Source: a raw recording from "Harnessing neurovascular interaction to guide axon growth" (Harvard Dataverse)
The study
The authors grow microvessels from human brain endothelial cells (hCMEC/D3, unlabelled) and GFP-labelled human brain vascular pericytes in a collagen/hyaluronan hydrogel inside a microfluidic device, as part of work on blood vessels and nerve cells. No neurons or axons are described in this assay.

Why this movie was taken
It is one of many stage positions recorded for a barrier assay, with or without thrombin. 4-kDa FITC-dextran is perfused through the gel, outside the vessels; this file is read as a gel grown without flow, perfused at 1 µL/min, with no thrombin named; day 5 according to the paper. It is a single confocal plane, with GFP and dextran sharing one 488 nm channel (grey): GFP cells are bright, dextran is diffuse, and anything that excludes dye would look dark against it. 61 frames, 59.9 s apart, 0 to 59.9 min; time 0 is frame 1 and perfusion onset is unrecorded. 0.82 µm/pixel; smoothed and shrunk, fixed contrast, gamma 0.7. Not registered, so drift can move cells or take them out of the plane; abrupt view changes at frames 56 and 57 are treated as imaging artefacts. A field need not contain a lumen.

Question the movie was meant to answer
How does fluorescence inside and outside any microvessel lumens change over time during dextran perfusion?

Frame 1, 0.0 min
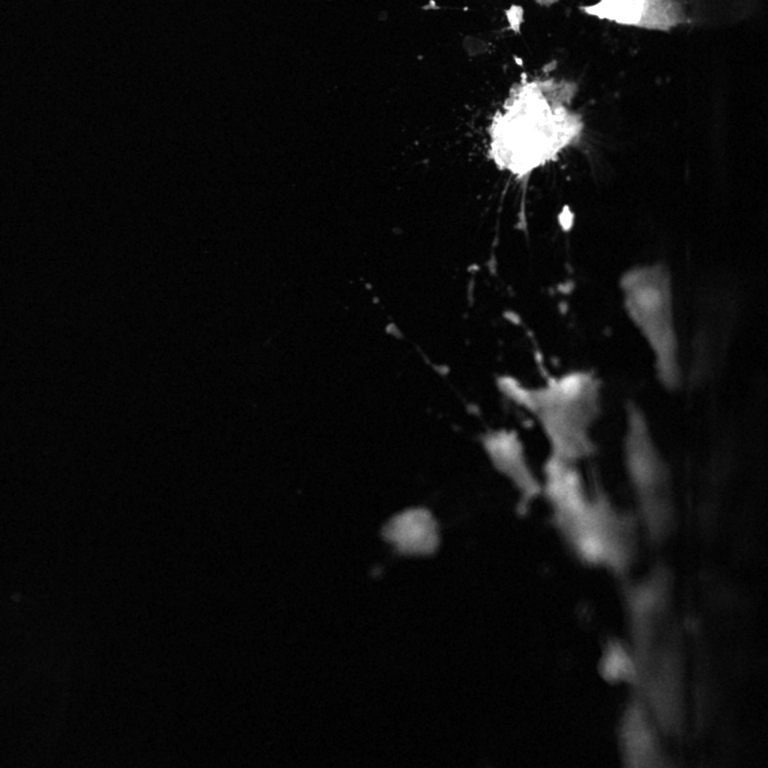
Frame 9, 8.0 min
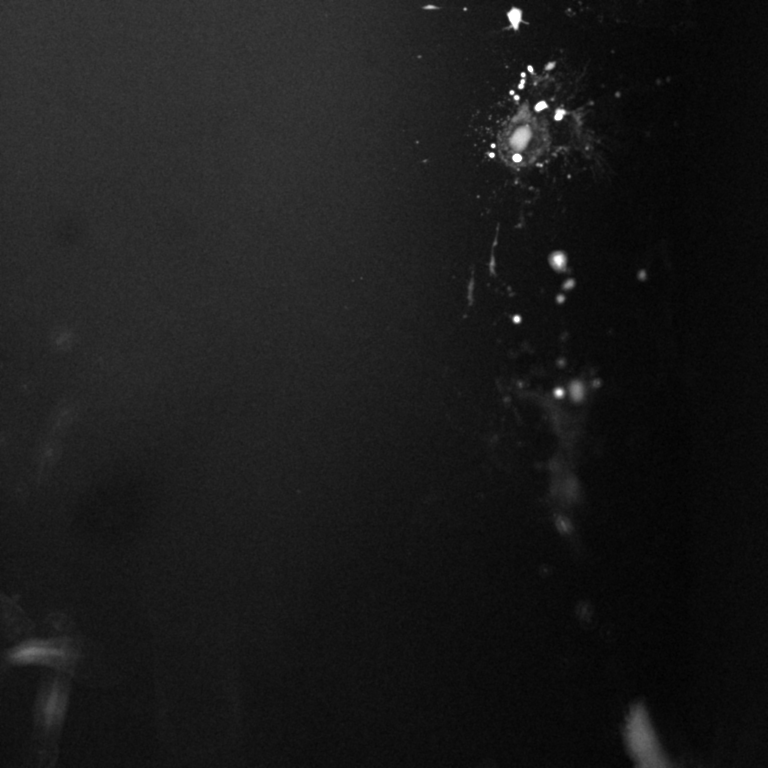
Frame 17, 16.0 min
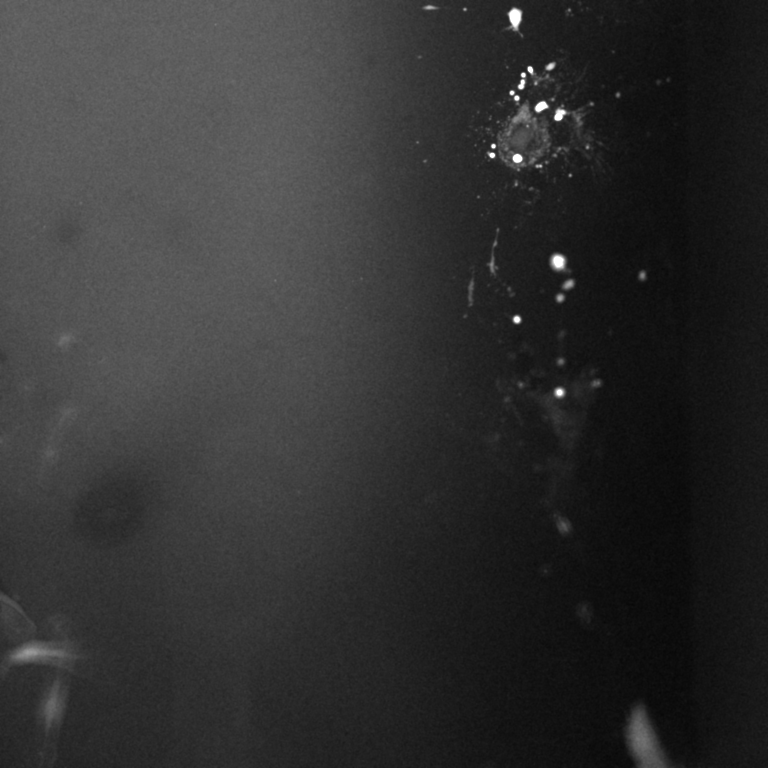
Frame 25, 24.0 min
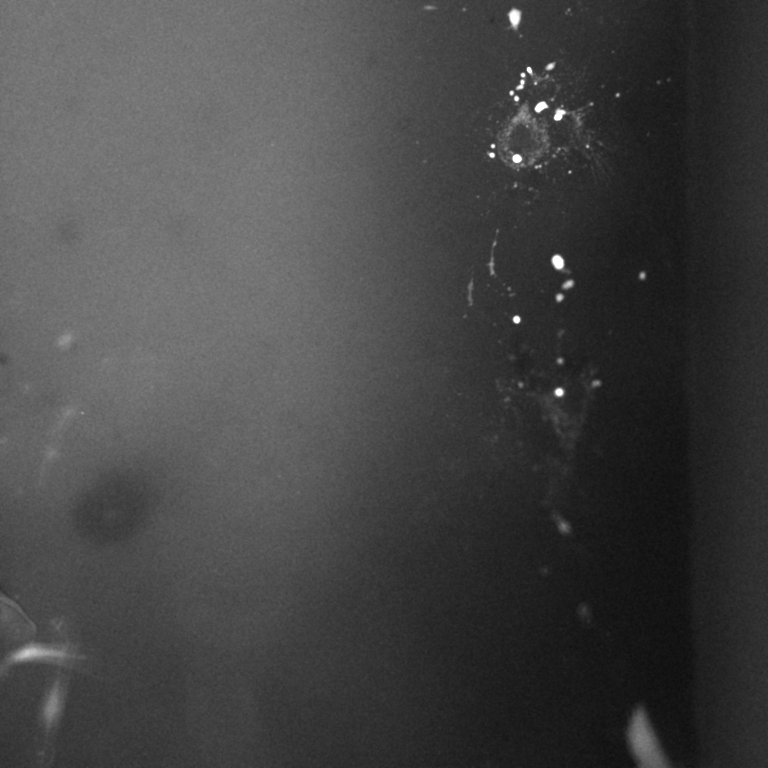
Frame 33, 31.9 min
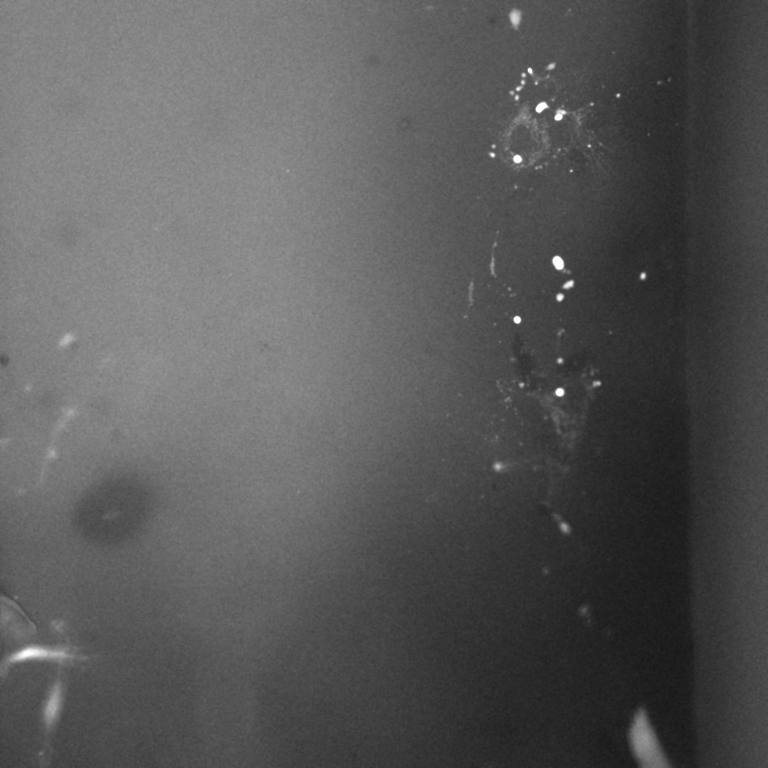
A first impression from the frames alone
A pericyte empties of GFP in two steps, cytoplasm in minutes and nucleus over about 20 min, while small spheres stay bright. Frames show the saturated cell collapse by 3 min with a brief haze, leaving a compact, probably nuclear pool that fades smoothly until about 22 min, and a granular body with persistent bright spheres. Soluble GFP can cross nuclear pores slowly, so plasma membrane rupture with a still-present nuclear envelope would give this sequence. The spheres would be resealed blebs acting as an internal control against bleaching. That is inference. If right, one cell gives a timed readout of lysis, nuclear leakage and bleb sealing during perfusion.

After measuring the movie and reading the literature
Bursting pericyte loses GFP before its nucleus does
As dye-carrying fluid arrives, one GFP pericyte drops most of its cytoplasmic GFP within about a minute, while a compact pool, probably its nucleus, drains over the next 15 to 20 minutes and most nearby bright spheres keep much of theirs.

Untested first: no DNA, membrane-integrity or envelope marker and no z-stack exist, so "nucleus", "rupture" and "envelope" are inferences. The two-step sequence is resolved in one cell, with one blurred second case among 12 large bright objects, and in none of five other movies.

In that cell the observation is solid. A steady, saturated pericyte (frames 1-3) loses most cytoplasmic GFP in one interval: 251 (clipped) to 64, then 31. A faint haze lies to its right at frame 4 only, though other cells were lost then too. A granular body, filaments, spheres and one oval pool remain, in register to under 0.8 px. Defocus or bleaching would not do this.

The pool is unsaturated from frame 7. Its half-maximum area stays 313-332 px to frame 13 and its normalised profile matches frame 7 at 0.998 at frame 10, drifting to 0.980 with slight narrowing by frame 13. It halves in 4.1 min and a dark void ringed by granules is left. It therefore dims in place, as a compartment emptying across a barrier would; release from binding sites would look alike. The decay speeds up whatever display gamma is assumed, so it is not a clean single exponential.

The spheres are an imperfect control: six measurable ones kept 0.52-1.07 against 0.04 for the pool, but five of the six declined, one more vanished, the largest are clipped, and several already had signal before lysis. Only one looks new at frame 4. "Resealed blebs" is not shown.

The first reader missed the setting. Over frames 3-5, 7 of 12 large objects vanished without leaving a pool, an eighth probably shifted by 34 px, and dextran began to rise. Those seven may have lysed or been torn away. None of 27 objects in five other movies was lost abruptly, but those movies start with dextran present and may miss the onset. The trigger is unknown.

Processing: the movie is one confocal plane, smoothed, shrunk and gamma-adjusted, not a projection. Clipping hides the true size of step 1 and anything inside the cell before frame 4; gamma shifts tau only between 4.2 and 4.9 min; neither makes one pool fade beside retained spheres. A single plane cannot exclude axial change within the pool.

Nearest known work is EGFP passing the nuclear envelope about 100-fold slowed in intact cells, and plasma membranes opened with nuclei intact. The paper passages read do not mention the event. It is a well-timed single case of a known kind, and a warning that cells in this field were disrupted as perfusion began.

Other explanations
1) Focus shift or cell leaving the plane: about 3%. Granules, filaments and spheres stay in register.
2) Photobleaching: under 2% for step 1; as sole cause of step 2 about 2%, since spheres kept 0.52-1.07 against 0.04.
3) GFP released slowly from binding sites or a condensate inside the nucleus: about 13%; not separable here. A fixed outline fits it equally.
4) Pool is not the nucleus (vacuole, bleb, thick cell fragment): about 8%. Its place becomes a central void ringed by granules, but the void is larger than the pool.
5) Chemical quenching (for example pH) instead of efflux: about 5%; haze outside argues against it, sealed spheres do not.
For the 7 vanished neighbours: lysis, tearing off or wash-out are all open; one body visibly shifted, so mechanical disturbance did occur.
Trigger: osmotic, shear or moving fluid interface. Mirror-like shapes near x 680-690 in frames 1-4 gave only 0.54-0.63 correlation: a hint, no more.

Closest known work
Nearest: PMC5388937 (opened in passages), a review reporting Wei and colleagues: EGFP crosses the nuclear envelope both ways, about 100-fold slower than free diffusion. Same: the envelope slows GFP. Differs: intact cells, FRAP.
PMC3928296 (opened in passages): 27-kDa GFP is below the passive cutoff; digitonin opens the plasma membrane with nuclei intact. Same: open cell, working envelope. Differs: single-molecule routes, no drainage of expressed GFP.
PMC7474079 (opened in passages): soluble GFP leaks from membrane-damaged cells while a nuclear protein (SOX2) stays. Differs: frozen sections, no kinetics.
PMC6294780 (opened in passages): nucleus rounds and condenses at pyroptotic rupture, proteins spill. Differs: trigger; no nuclear GFP drainage in the passages read.
PMC3473031 (opened in passages): air-bubble contact injures endothelial cells; bears only on one possible trigger.
Left as new: a minute-scale record, in one pericyte, of cytoplasmic GFP loss followed by pool drainage. Searches were limited to open papers and cannot show it is unpublished.

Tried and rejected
Drift (none). Free-offset exponential fits, tau 5.3-7 min, gave negative offsets because the granular ring is a poor baseline; extracellular baseline used instead. Fixed-mask cross-movie test gave false losses from motion and a temporary view change in dev3 field04; replaced by a neighbourhood maximum. My first count of 8 of 12 abruptly lost included a body that probably moved; corrected to 7. A left-to-right lysis front: losses at frames 4 and 5 do not order cleanly by position. Mirror test for an interface: inconclusive.

